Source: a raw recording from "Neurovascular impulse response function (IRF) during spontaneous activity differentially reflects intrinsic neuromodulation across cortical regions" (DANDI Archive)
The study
The authors image the dorsal cortex of awake, head-fixed mice with a wide-field microscope and test whether the coupling between neuronal activity and blood vessels depends on neuromodulation (norepinephrine or acetylcholine) and arousal, and differs across cortical regions.

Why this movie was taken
It is one of many spontaneous-activity runs, with no stimulus, and was not chosen for what it shows. Female Thy1-jRGECO1a mouse, about 11 months old; one of two imaged hemispheres, front up, midline at left. Four simultaneous panels, left to right: neuronal calcium (jRGECO1a), acetylcholine (GRAB-ACh), total hemoglobin change (blood volume), deoxyhemoglobin change; brighter means more. Vessel outlines or dimming in panels 1-2 can be artefacts. Single cells are not resolved. The movie is processed change from baseline, smoothed, masked, with two 10 Hz frames averaged: 141 frames, about 0.2 s apart, 0 to 28 s. Scale not recorded; motion and bleaching not corrected in making the clip. Pupil diameter (run median 0.14 of eye diameter) is 0.11-0.13 until about 14 s, mostly 0.15-0.17 until about 25 s, then 0.13. Whisking stays low (0.03-0.10; run maximum 1.00).

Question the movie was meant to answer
How do calcium, acetylcholine and hemoglobin vary over the cortex in space and time during spontaneous activity, and how do they relate to each other and to arousal?

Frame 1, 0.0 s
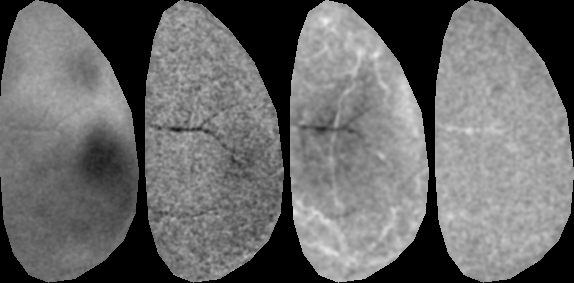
In this awake mouse, excitatory pyramidal neurons drive cortical activity, and jRGECO1a reports their pooled calcium. Axons from the basal forebrain release acetylcholine, which GRAB-ACh reports and which usually rises with arousal. Active neurons, along with astrocytes and interneurons, signal to arterioles. In other work these dilate about a second later, raising total hemoglobin, and inflow normally outstrips oxygen use, so deoxyhemoglobin falls. Neuromodulators also act on vessels directly, so the run asks how closely blood follows neurons as spontaneous arousal drifts.

The mouse is now in a low-arousal state, with a small pupil and little whisking. Its cortex is nonetheless not uniform: neurons in a lateral patch, probably whisker somatosensory cortex, are more than 3% below their baseline calcium, and posterior neurons are mildly below theirs, while medial-frontal and lateral-edge neurons are above. A smaller frontolateral patch dips only just below baseline but stands out from its active surroundings. The paired dips could reflect connected sensory and motor areas pausing together, but one frame cannot show that. Acetylcholine is nearly even, slightly lower laterally; its dark branching lines are probably vessel absorption. Blood volume is higher along several surface vessels and toward the front and back than centrally, so it does not mirror calcium, perhaps because it reflects earlier activity. Deoxyhemoglobin is almost flat.

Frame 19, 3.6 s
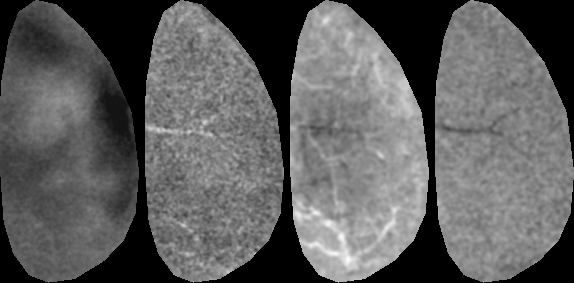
Neuron populations are switching between higher and lower activity several times within these few seconds, with no matching movement: whisking stays low and the pupil small. Such fast regional swings are typical of quiet wakefulness, when cortical networks drift between active and silent phases. The frontolateral patch goes from dip to peak by 0.8 s, as the lateral, probably whisker, site returns only to baseline. The lateral edge bursts at 1.4 s, and at 2.2-2.4 s frontolateral and lateral cortex are high together, which supports the suggested sensory-motor link. Frontolateral neurons fire hardest at 3.2 s, then collapse within 0.2 s; the lateral edge and frontal pole are deeply silent by 3.6 s, leaving central-frontal neurons relatively active.

Blood volume swings more slowly, rising across the hemisphere at about 0.8 s and again at 2.8 s and falling after each. Both rises trail a modest rise in overall calcium by well under a second, so blood may be following pooled activity rather than each local switch. Posterior surface vessels stay full throughout. Deoxyhemoglobin falls about 2 uM by 1.4 s and again at 3.0 s, twice as much in a transverse vessel, probably a vein carrying better-oxygenated blood.

The same vessel flips to bright in GRAB-ACh, probably residual absorption. Acetylcholine signal is higher from about 1 to 3 s and back down by 3.6 s, much as deoxyhemoglobin is lower, so release is uncertain.

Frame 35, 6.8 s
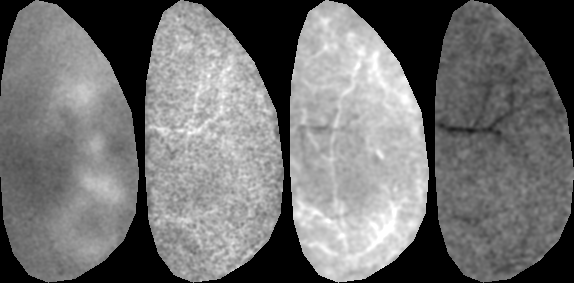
Blood is now flowing into the cortex faster than neurons use its oxygen. By 4.6 s, blood volume had sagged centrally and posterior vessels had partly faded, while deoxyhemoglobin rose. Total hemoglobin then climbs across the hemisphere, with a front-to-back vessel filling; it is probably a pial artery, as it is absent from the deoxyhemoglobin map. Deoxyhemoglobin falls, steeply after 6.2 s and most in the transverse vein and its branches, strengthening the reading that better-oxygenated blood is draining there.

Neurons stay patchy at first: frontolateral neurons burst strongly at 4.0 s and again at 4.6-4.8 s, lateral-edge neurons at 5.0 s and from 6.0 to 6.6 s, while a posterolateral, possibly visual, patch lasts about 2 s. From 5.8 s activity also becomes widespread, with mean calcium over the hemisphere rising to about 1% above baseline at 6.4 s. Blood volume peaks about 0.4 s later, at 6.8 s, so neurovascular coupling could explain a cortex-wide rise, although its size leaves room for an added global drive or vasomotion. Acetylcholine dips at 4.6-4.8 s and is highest at 6.8 s without pupil dilation; it might contribute, but both its vessel pattern and its timing mirror deoxyhemoglobin, so residual absorption may account for much of the swing.

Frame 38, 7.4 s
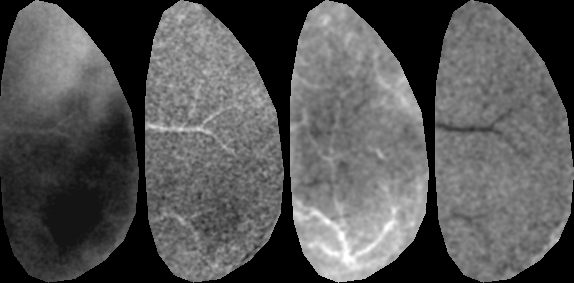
Cortical neurons fall silent region after region, much as in the travelling "down" phases described in quiet or drowsy animals. At 7.0 s calcium collapses in central-frontal cortex while lateral, probably whisker, neurons stay active. By 7.2 s the frontal pole is recovering and a posterolateral, possibly visual, patch is already deeply depressed; by 7.4 s most of the posterior and lateral cortex, about two thirds of the hemisphere, is low while frontal neurons are active. Silence thus reaches the back about 0.2-0.4 s after the front, suggesting loss of excitation through connected networks, though successive independent pauses would look similar.

Blood volume drains centrally and the front-to-back artery fades, while posterior vessels stay full; deoxyhemoglobin starts back toward baseline. This begins too soon to be a usual response to the silence, so the earlier hyperemia is probably just ending. Acetylcholine declines, most over the silent posterolateral cortex. Shared network state could lower both, but signal crosstalk is possible, and the small pupil shows no arousal.

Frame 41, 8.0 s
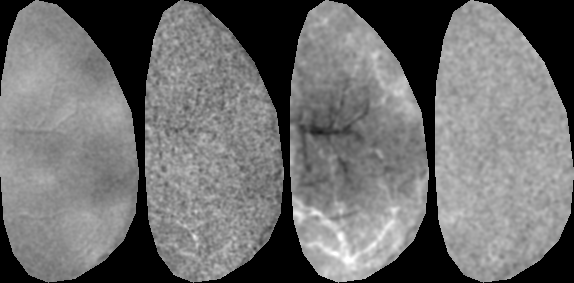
Cortical neurons emerge from the silent phase in under a second, which fits a brief network "down" state. Recovery does not simply retrace the front-to-back spread: calcium climbs first in far posterolateral cortex (7.6 s) while lateral, probably whisker, neurons stay depressed. By 7.8 s the frontal pole and lateral edge overshoot, and by 8.0 s most regions share a similar level, with a shallow lateral dip left. Several regions probably reignite separately, perhaps through thalamic input or rebound excitability. The small pupil argues against an arousal trigger.

Blood leaves central cortex until 7.6 s, when tissue volume bottoms out about 0.6 s after the silence began there. That delay fits a vascular response to the silence, on top of a hyperemia that was already ending. Total hemoglobin in the transverse vein and its branches keeps falling to 8.0 s, although brain movement at 7.6 s may sharpen their outline. Deoxyhemoglobin returns to an even baseline as volume falls, so mainly oxygenated blood is being lost. Posterior vessels remain full despite the deep silence there. The vein fades from GRAB-ACh and deoxyhemoglobin together, strengthening the absorption reading; acetylcholine's posterolateral dip also vanishes as calcium recovers, so crosstalk remains possible.

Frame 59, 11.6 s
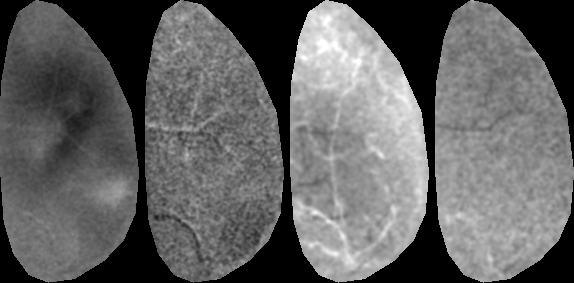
The cortex is now pausing and reigniting by territory, while blood slowly refills it. Posterolateral, possibly visual, neurons begin to fall silent by 8.6 s as lateral and frontolateral neurons burst together. This silence deepens to 9.8 s, briefly engulfing about 70% of the hemisphere at 9.4 s, and clears only by 11.0 s, outlasting the earlier sub-second pause. Frontal neurons are repeatedly active meanwhile, from 9.6 s. Lateral neurons dip at 10.4 s, then fire strongly in an arc at 10.6-10.8 s. By 11.6 s an oblique strip around a more active central patch is depressed, much as in the frontal half at 9.2 s, so fixed connectivity probably shapes these pauses.

The front-to-back artery refills by 8.6 s, too early for those bursts but 0.6 s after calcium had recovered across the cortex. Blood volume then climbs most at the front, where neurons are active, and eases by about 0.8 uM over the silent posterolateral cortex, which suggests regional neurovascular coupling. By 11.6 s the transverse vein loses deoxyhemoglobin, suggesting a second, milder hyperemia, whereas a posterior vessel had gained it, so part of that posterior filling is probably venous. Acetylcholine signal dips with the posterolateral silence and largely recovers within 0.4 s of calcium. The dip is larger than the 3-9% jRGECO1a crosstalk measured on a similar microscope (PMC11177117) would give, so less release is plausible, but shared timing keeps this uncertain.

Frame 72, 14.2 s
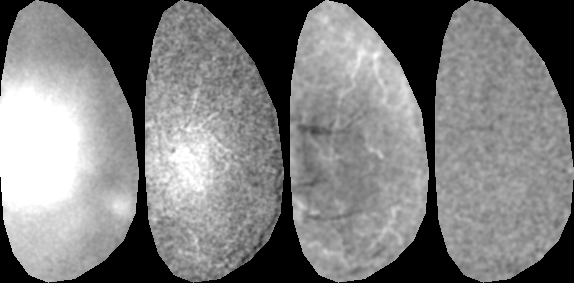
Neurons across medial and central cortex have just discharged together. Calcium was unremarkable there at 13.8 s and now exceeds the display range over a smooth dome covering a quarter of the hemisphere, spanning probable motor, limb-somatosensory and parietal or retrosplenial areas; calcium is raised over nearly all the cortex around it. Its size and disregard for territory set it apart from the preceding pattern, in which the lateral edge fired at 12.0 s, fell silent by 12.4 s and partly reignited by 12.8 s. Recurrent excitation probably recruited neighbouring areas. An arousal-linked burst fits the pupil dilating from about now, but whisking stays low, and large, brief interictal-like events are known in some GCaMP6 mice (PMC5604087).

GRAB-ACh rises in a focus within the same territory while deoxyhemoglobin barely changes. Where calcium is still within range, the rise is about 15-20% of the calcium rise. On a similar microscope jRGECO1a adds only 3-9% to this channel (PMC11177117), so local acetylcholine release is likely, with crosstalk contributing.

The milder hyperemia had already ended: the transverse vein's deoxyhemoglobin dip faded by 13.4 s. Posterior vessels then lose their signal within 0.4 s, perhaps partly through brain movement. Blood has not yet had time to answer this burst.

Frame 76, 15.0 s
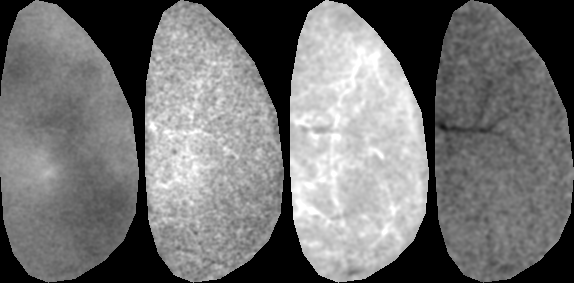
The burst has ended, and blood now rushes into the cortex behind it. By 14.4 s calcium contracts to a medial core, and by 14.8 s the dome is gone, so the neurons stopped firing almost together, probably through inhibition and adaptation. Lateral, probably whisker, neurons reactivate at 14.6-14.8 s while posterolateral neurons dip below baseline; by 15.0 s only a small medial focus stands out from a cortex near baseline.

Blood volume climbs from 14.6 s, 0.4 s after the peak of the burst, and is high everywhere by 15.0 s, with the front-to-back artery full. The filling is graded like the calcium rise, largest in the dome and smaller in the weakly active surround, which is strong evidence for local neurovascular coupling. Deoxyhemoglobin falls hemisphere-wide and most in the transverse vein, so inflow outpaces oxygen use. The smaller filling outside the dome could follow the weak activity there, conducted dilation or arousal drive.

GRAB-ACh broadens across the cortex as calcium falls, so calcium crosstalk alone cannot explain it. Acetylcholine release with the dilating pupil is possible, but the broadening keeps step with falling deoxyhemoglobin, which could by itself account for it. Paired bright-dark vessel edges indicate brain movement, perhaps a small body movement despite low whisking.

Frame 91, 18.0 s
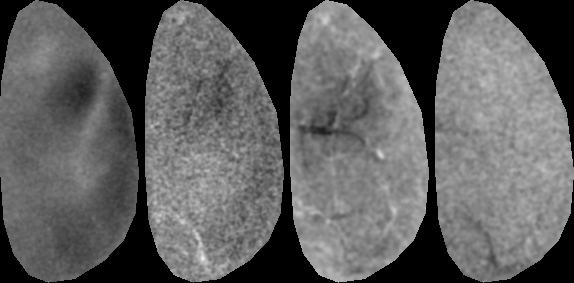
Neurons discharge together a second time, and blood refills modestly behind them before draining. At 16.0 s calcium rises over most of the hemisphere, strongest in medial, central and posterior cortex and weaker frontally, and is largely gone by 16.4 s. Recurrence after about 1.8 s over similar territory suggests an excitable network rather than an isolated event, though two events cannot show a rhythm. Activity then shifts backward from a frontolateral focus through lateral cortex to a more posterior patch by 17.6 s, as frontolateral neurons fall deeply silent.

Blood volume is falling from its 15.2 s peak at 16.0 s, then rises again to 16.6 s, most laterally. This follows the second discharge by about 0.6 s, as neurovascular coupling predicts, but reaches less than half the first peak. Deoxyhemoglobin, already low at 15.2 s, is lowest at 17.0-17.2 s in the transverse and a curved posterior vein. So a smaller filling is followed by a deeper washout, and flow probably stays high while oxygenated blood reaches the veins. By 18.0 s deoxyhemoglobin is near baseline and frontal-central volume has dropped, perhaps through constriction.

GRAB-ACh rises with the second discharge and peaks at 16.2 s, more than crosstalk of the usual size would give, so release is plausible. It stays broadly high after calcium falls, then declines, most frontolaterally, despite the dilated pupil. Its bright veins mirror deoxyhemoglobin, so absorption contributes.

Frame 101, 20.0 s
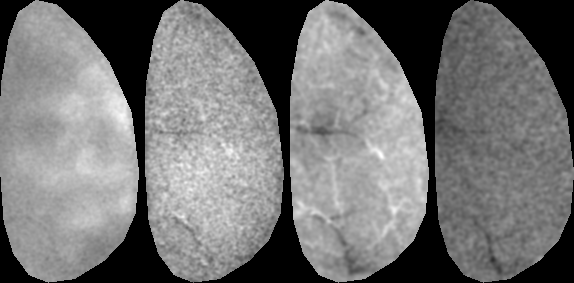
Cortical neurons return from a regional silence to widespread activity, but blood starts refilling the cortex before they do. The frontolateral pause lingers to 18.4 s, drifts toward the lateral edge and weakens by 18.6 s. Lateral neurons restart at 19.0 s and a frontolateral strip at 19.4 s, then calcium rises over nearly the whole hemisphere by 19.6-20.0 s, highest along the lateral edge. Unlike the medial domes, this activation is patchy and graded, closer to a persistent active state than a synchronous discharge.

Blood volume climbs from 18.0 s and the front-to-back artery has refilled by 19.0 s, while calcium is still below baseline over most of the cortex, so this rise cannot answer the activation. Rebound from the preceding drain, vasomotion and arousal drive are all plausible. Deoxyhemoglobin peaks at 18.4 s, then falls everywhere through 20.0 s, while blood volume eases until 19.6-19.8 s and then starts to recover, again lagging as fresh blood washes through.

Acetylcholine bottoms near 18.6 s and is high by 20.0 s, most centrally and posteriorly rather than laterally where calcium peaks. With the dilated pupil, this suggests renewed release, though falling deoxyhemoglobin could exaggerate it, and brain movement outlines vessels at 19.6 s.

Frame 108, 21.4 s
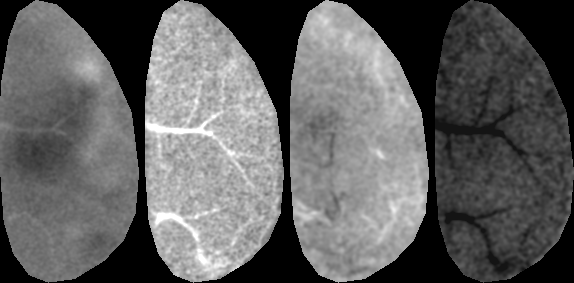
Blood surges into the cortex behind the widespread activation, and central and medial neurons then fall silent. Calcium peaks over almost the whole hemisphere at 20.2 s, highest frontolaterally and laterally with a smaller medial focus, then subsides over about a second. A frontolateral, possibly motor, patch persists and re-peaks at 20.8-21.0 s. By 21.4 s calcium is low over much of the territory of the earlier medial dome and along an oblique arm toward that patch. The pupil is still dilated, so regional "down" states can apparently occur without a return to low arousal; adaptation or inhibition may end firing.

Blood volume rises across the hemisphere from 20.4 s and peaks at 20.6-20.8 s, about 0.5 s after calcium, a clear cortex-wide instance of blood following neurons. Deoxyhemoglobin drops sharply over the same half second, most in the transverse and curved posterior veins, and is lowest at 21.0-21.2 s. It stays low while central volume eases and the front-to-back artery falls below baseline by 21.4 s, probably constricting, so venous washout outlasts arterial filling.

GRAB-ACh is highest at 20.8 s and declines by about a third to 21.4 s while deoxyhemoglobin stays low, so absorption does not explain that decline. It shows no clear dip over the silent cortex, which argues against simple calcium crosstalk. Its bright veins, now faintly present even in jRGECO1a, show that absorption still contaminates it.

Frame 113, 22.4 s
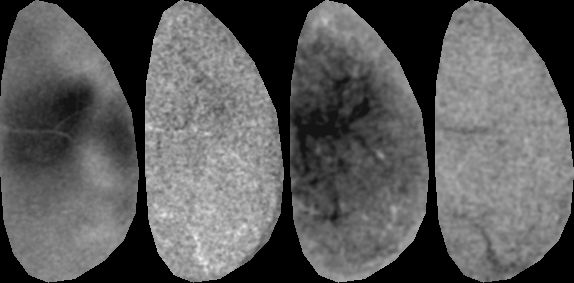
Neurons in central cortex stay mostly silent while blood drains from the same area. Silence deepens and spreads frontolaterally at 21.6 s, eases at 21.8 and 22.2 s, and returns at 22.0 and 22.4 s. The frontolateral patch recovers after 21.6 s and flares at 22.0-22.2 s, even while central neurons are silent. This resembles delta-like alternation of active and silent phases, despite the dilated pupil, but 0.2 s sampling cannot fix its rate. By 22.4 s lateral neurons are silent too, with a more active strip between.

Blood volume, already easing, falls steeply, most around the transverse vein and its branches, sparing the frontal pole and rim. Deoxyhemoglobin returns almost to baseline, so mostly oxygenated blood is lost, probably through arteriolar constriction. The decline began as the preceding activation subsided and deepens as the silence persists, so withdrawal of neuronal drive can explain it; active constriction or vasomotion could add to it.

GRAB-ACh's veins fade in step with deoxyhemoglobin, again showing absorption. Over tissue the signal falls only mildly although deoxyhemoglobin climbs most of the way back, so absorption is not the whole signal; the frontal-central decline may include reduced release.

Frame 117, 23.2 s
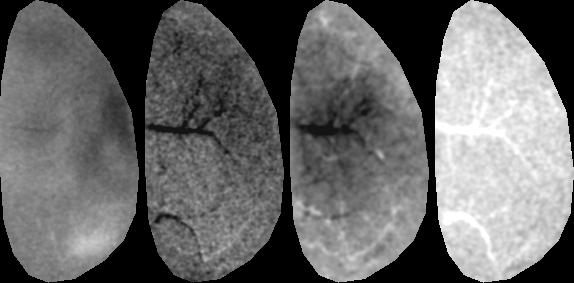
Deoxygenated blood now builds up across the cortex after the drop in inflow. Blood volume reaches its lowest level at 22.6-22.8 s. Deoxyhemoglobin is near baseline at 22.6 s, then climbs everywhere by 23.2 s, most in the transverse and curved posterior veins. Total hemoglobin in the transverse vein stays low, so its blood is probably much less oxygenated. This is the mirror image of the earlier washouts: slow flow lets tissue extract more oxygen, and veins show it after the arterial change. Frontal and posterior volume is already recovering by 23.0-23.2 s.

Neuronal silence shifts frontolaterally at 22.6 s, deepens from the lateral edge toward midline at 22.8 s, when it covers about half the hemisphere, then clears by 23.2 s except for a lateral dip, while posterolateral, possibly visual, neurons stay active. Refilling begins together with this recovery, too close to be its usual vascular response. Vasomotion could start it, or the end of an earlier constriction.

GRAB-ACh dims frontally from 22.6 s, just as deoxyhemoglobin rises through baseline, and that rise is also larger in frontal-central than posterior cortex. Absorption can therefore explain both the dimming and its frontal bias, and its dark veins show the same effect. A fall in release cannot be separated from it.

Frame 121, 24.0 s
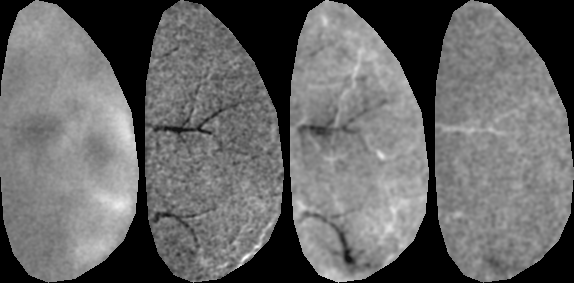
Fresh blood now clears the deoxygenated backlog as the cortex refills. Deoxyhemoglobin is still high at 23.4 s, then falls everywhere to slightly below baseline by 24.0 s, leaving only a faint transverse vein. Central blood volume recovers toward baseline throughout and the front-to-back artery reappears by 23.8 s, so inflow again leads venous clearance. The curved posterior vein loses total hemoglobin late, though brain movement, evident along the posterolateral rim, may exaggerate this.

Neurons reactivate around a persistent lateral pause: a frontolateral, possibly motor, patch starts at 23.4-23.6 s and peaks with the lateral edge at 23.8 s, then ends abruptly, leaving lateral-edge activity and a new medial dip. Mean calcium over the hemisphere climbs steadily through these frames, so blood and neurons recover almost together. Blood had begun refilling before the frontolateral burst, so that burst cannot have started it, but the wider recovery may sustain it.

GRAB-ACh drops further at 23.4 s over the whole cortex although deoxyhemoglobin barely changes, and is back in the next frame. So brief a dip is hard to assign to acetylcholine release and clearance, so it may be noise or residual artefact. Its later rise coincides with clearing deoxyhemoglobin and is equally uncertain.

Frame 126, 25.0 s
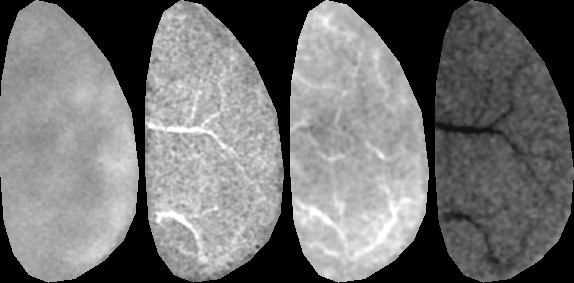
Neurons become active across almost the whole cortex, and oxygen-rich blood flushes through the veins, again trailing arterial filling. Posterolateral, possibly visual, neurons peak at 24.2 s, shallow medial and lateral dips merge across central cortex by 24.6 s, and by 25.0 s calcium is nearly even at almost 2% above baseline. This is a broad, quiet activation rather than a burst.

Blood volume is high and the front-to-back artery full by 24.2-24.4 s, whereas deoxyhemoglobin keeps falling to 25.0 s as that artery fades. The transverse vein's oblique lateral tributary stands out at 24.4 s, before the trunk darkens strongly, as expected if fresh blood drains toward the midline. The curved posterior vein's loss of total hemoglobin reverses within 0.2 s, so that loss was probably brain movement. Posterior vessels keep filling as central volume eases. Posterior neurons had been above baseline for more than a second before their 24.2 s peak, so regional neurovascular coupling is a reasonable explanation.

GRAB-ACh rises by 24.4 s, then dips slightly at 24.6 s although deoxyhemoglobin still falls, so absorption does not explain everything. Its veins do mirror deoxyhemoglobin, so renewed release is uncertain.

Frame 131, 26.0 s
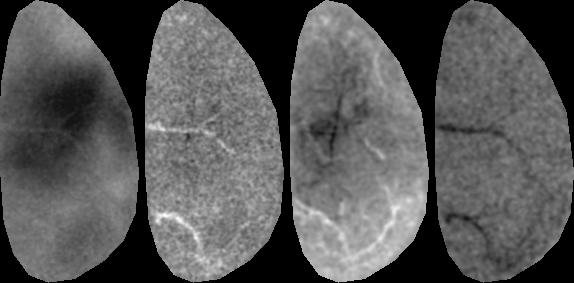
Frontolateral, possibly motor, neurons burst and then fall silent together with medial-central cortex, as the arteriole supply constricts. The burst holds at 25.2-25.4 s and is fading by 25.6 s, leaving a lateral strip active. By 26.0 s calcium is deeply low at the burst site and along an oblique band to medial cortex. This nearly repeats the 21.6 s silence and resembles the 7.0 s one, supporting fixed connectivity; burst-driven adaptation or inhibition probably contributes.

Central blood volume falls from 25.4 s and the front-to-back artery drops well below baseline by 25.8 s. That precedes the deepest silence, so it cannot be its response, but it accompanies the overall fall of calcium from the widespread activity of 25.0-25.2 s. Fading neuronal drive and vasomotion could both contribute. Posterior vessels ease yet stay filled. Deoxyhemoglobin is past its minimum and begins to rise, though blood in the veins is still well oxygenated.

GRAB-ACh peaks at 25.2 s and then declines broadly, without matching the silent band. The fall is larger than the small rise in deoxyhemoglobin would produce, so with the constricting pupil it probably includes falling release.

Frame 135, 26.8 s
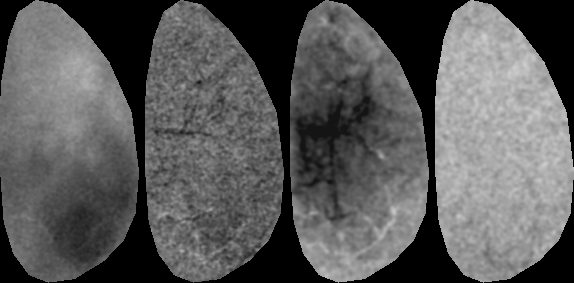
Blood drains steeply from central cortex as deoxygenated hemoglobin accumulates, while neurons hand activity from one territory to the next. Volume falls throughout, deepest along the transverse vein and its branches, and posterior vessels also fade by 26.8 s. The fall began before the 26.0 s silence, but that silence could now be deepening it at the usual delay. Deoxyhemoglobin's venous dip is gone by 26.6 s and the signal rises almost evenly, as expected if slowed flow leaves more time for oxygen extraction; veins do not yet stand out as they did at 23.2 s.

The central silence eases as the lateral edge falls silent at 26.2 s. Frontolateral, possibly motor, neurons burst at 26.4 s, then lateral, probably whisker, neurons at 26.6 s, consistent with sequential recruitment through motor-sensory connections. By 26.8 s both bursts have faded and posterolateral, possibly visual, neurons are silent.

GRAB-ACh falls broadly, consistent with waning release at a small pupil. Its faint lateral rise at 26.6 s could be crosstalk, and rising deoxyhemoglobin may exaggerate the decline.

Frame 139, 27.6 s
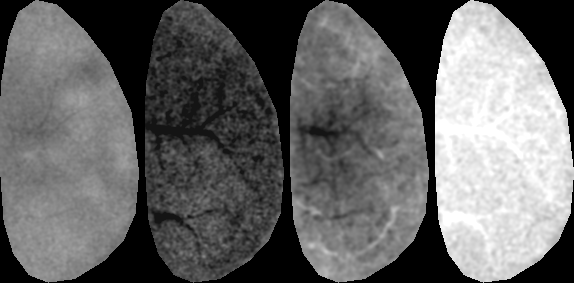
Deoxygenated blood now builds up across the cortex after the fall in inflow. Deoxyhemoglobin climbs from 27.0 s and nears the display ceiling by 27.6 s, with the transverse and curved posterior veins standing out from 27.2 s. Blood volume bottoms out at about 27.0 s and recovers only slightly by 27.4 s, while the transverse vein's total stays low. This repeats the 23.2 s sequence: venous oxygen loss trails the arterial trough by about 0.6 s. The trough comes a little over 4 s after the last, which fits vasomotion but also a similar spacing in overall neuronal activity.

Central-frontal and lateral, probably whisker, neurons burst together at 27.2 s while posterolateral neurons remain silent. By 27.4 s the bursts have collapsed and the silence has cleared, leaving calcium nearly even. The first slight refilling starts too close to these bursts to be their usual vascular response.

GRAB-ACh drops steeply by 27.6 s, most in frontal-central cortex and least at the back. Deoxyhemoglobin is likewise highest in frontal-central and lowest in posterior cortex, so absorption can explain the drop and its pattern. Falling acetylcholine release at the small pupil is possible but not shown.

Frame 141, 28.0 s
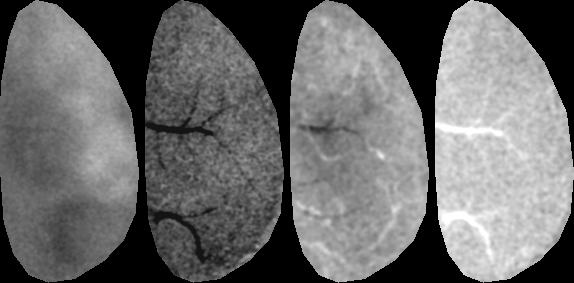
Fresh blood is now clearing the deoxygenated backlog, first from the tissue and then from the veins. Deoxyhemoglobin falls across the cortex from 27.8 s as central volume keeps rising. By 28.0 s the transverse and curved posterior veins stand out brightly, while the transverse vein's lateral tributaries have faded more than its trunk. This order supports drainage toward the midline, with inflow leading venous clearance as at 24.0 s. Most of the refill comes at 27.6-28.0 s, about 0.4-0.8 s after the 27.2 s bursts, so those bursts may be driving it; vasomotion remains an alternative.

Lateral, probably whisker, neurons reactivate in patches at 27.8 s and merge into a broad active zone by 28.0 s, as medial-central and posterior, possibly visual, neurons fall silent. The territories resemble earlier ones, consistent with fixed connectivity.

GRAB-ACh recovers within 0.4 s, most frontally, where deoxyhemoglobin also clears first, and with the pupil still small. This makes absorption the likeliest cause of both the 27.6 s drop and its reversal.

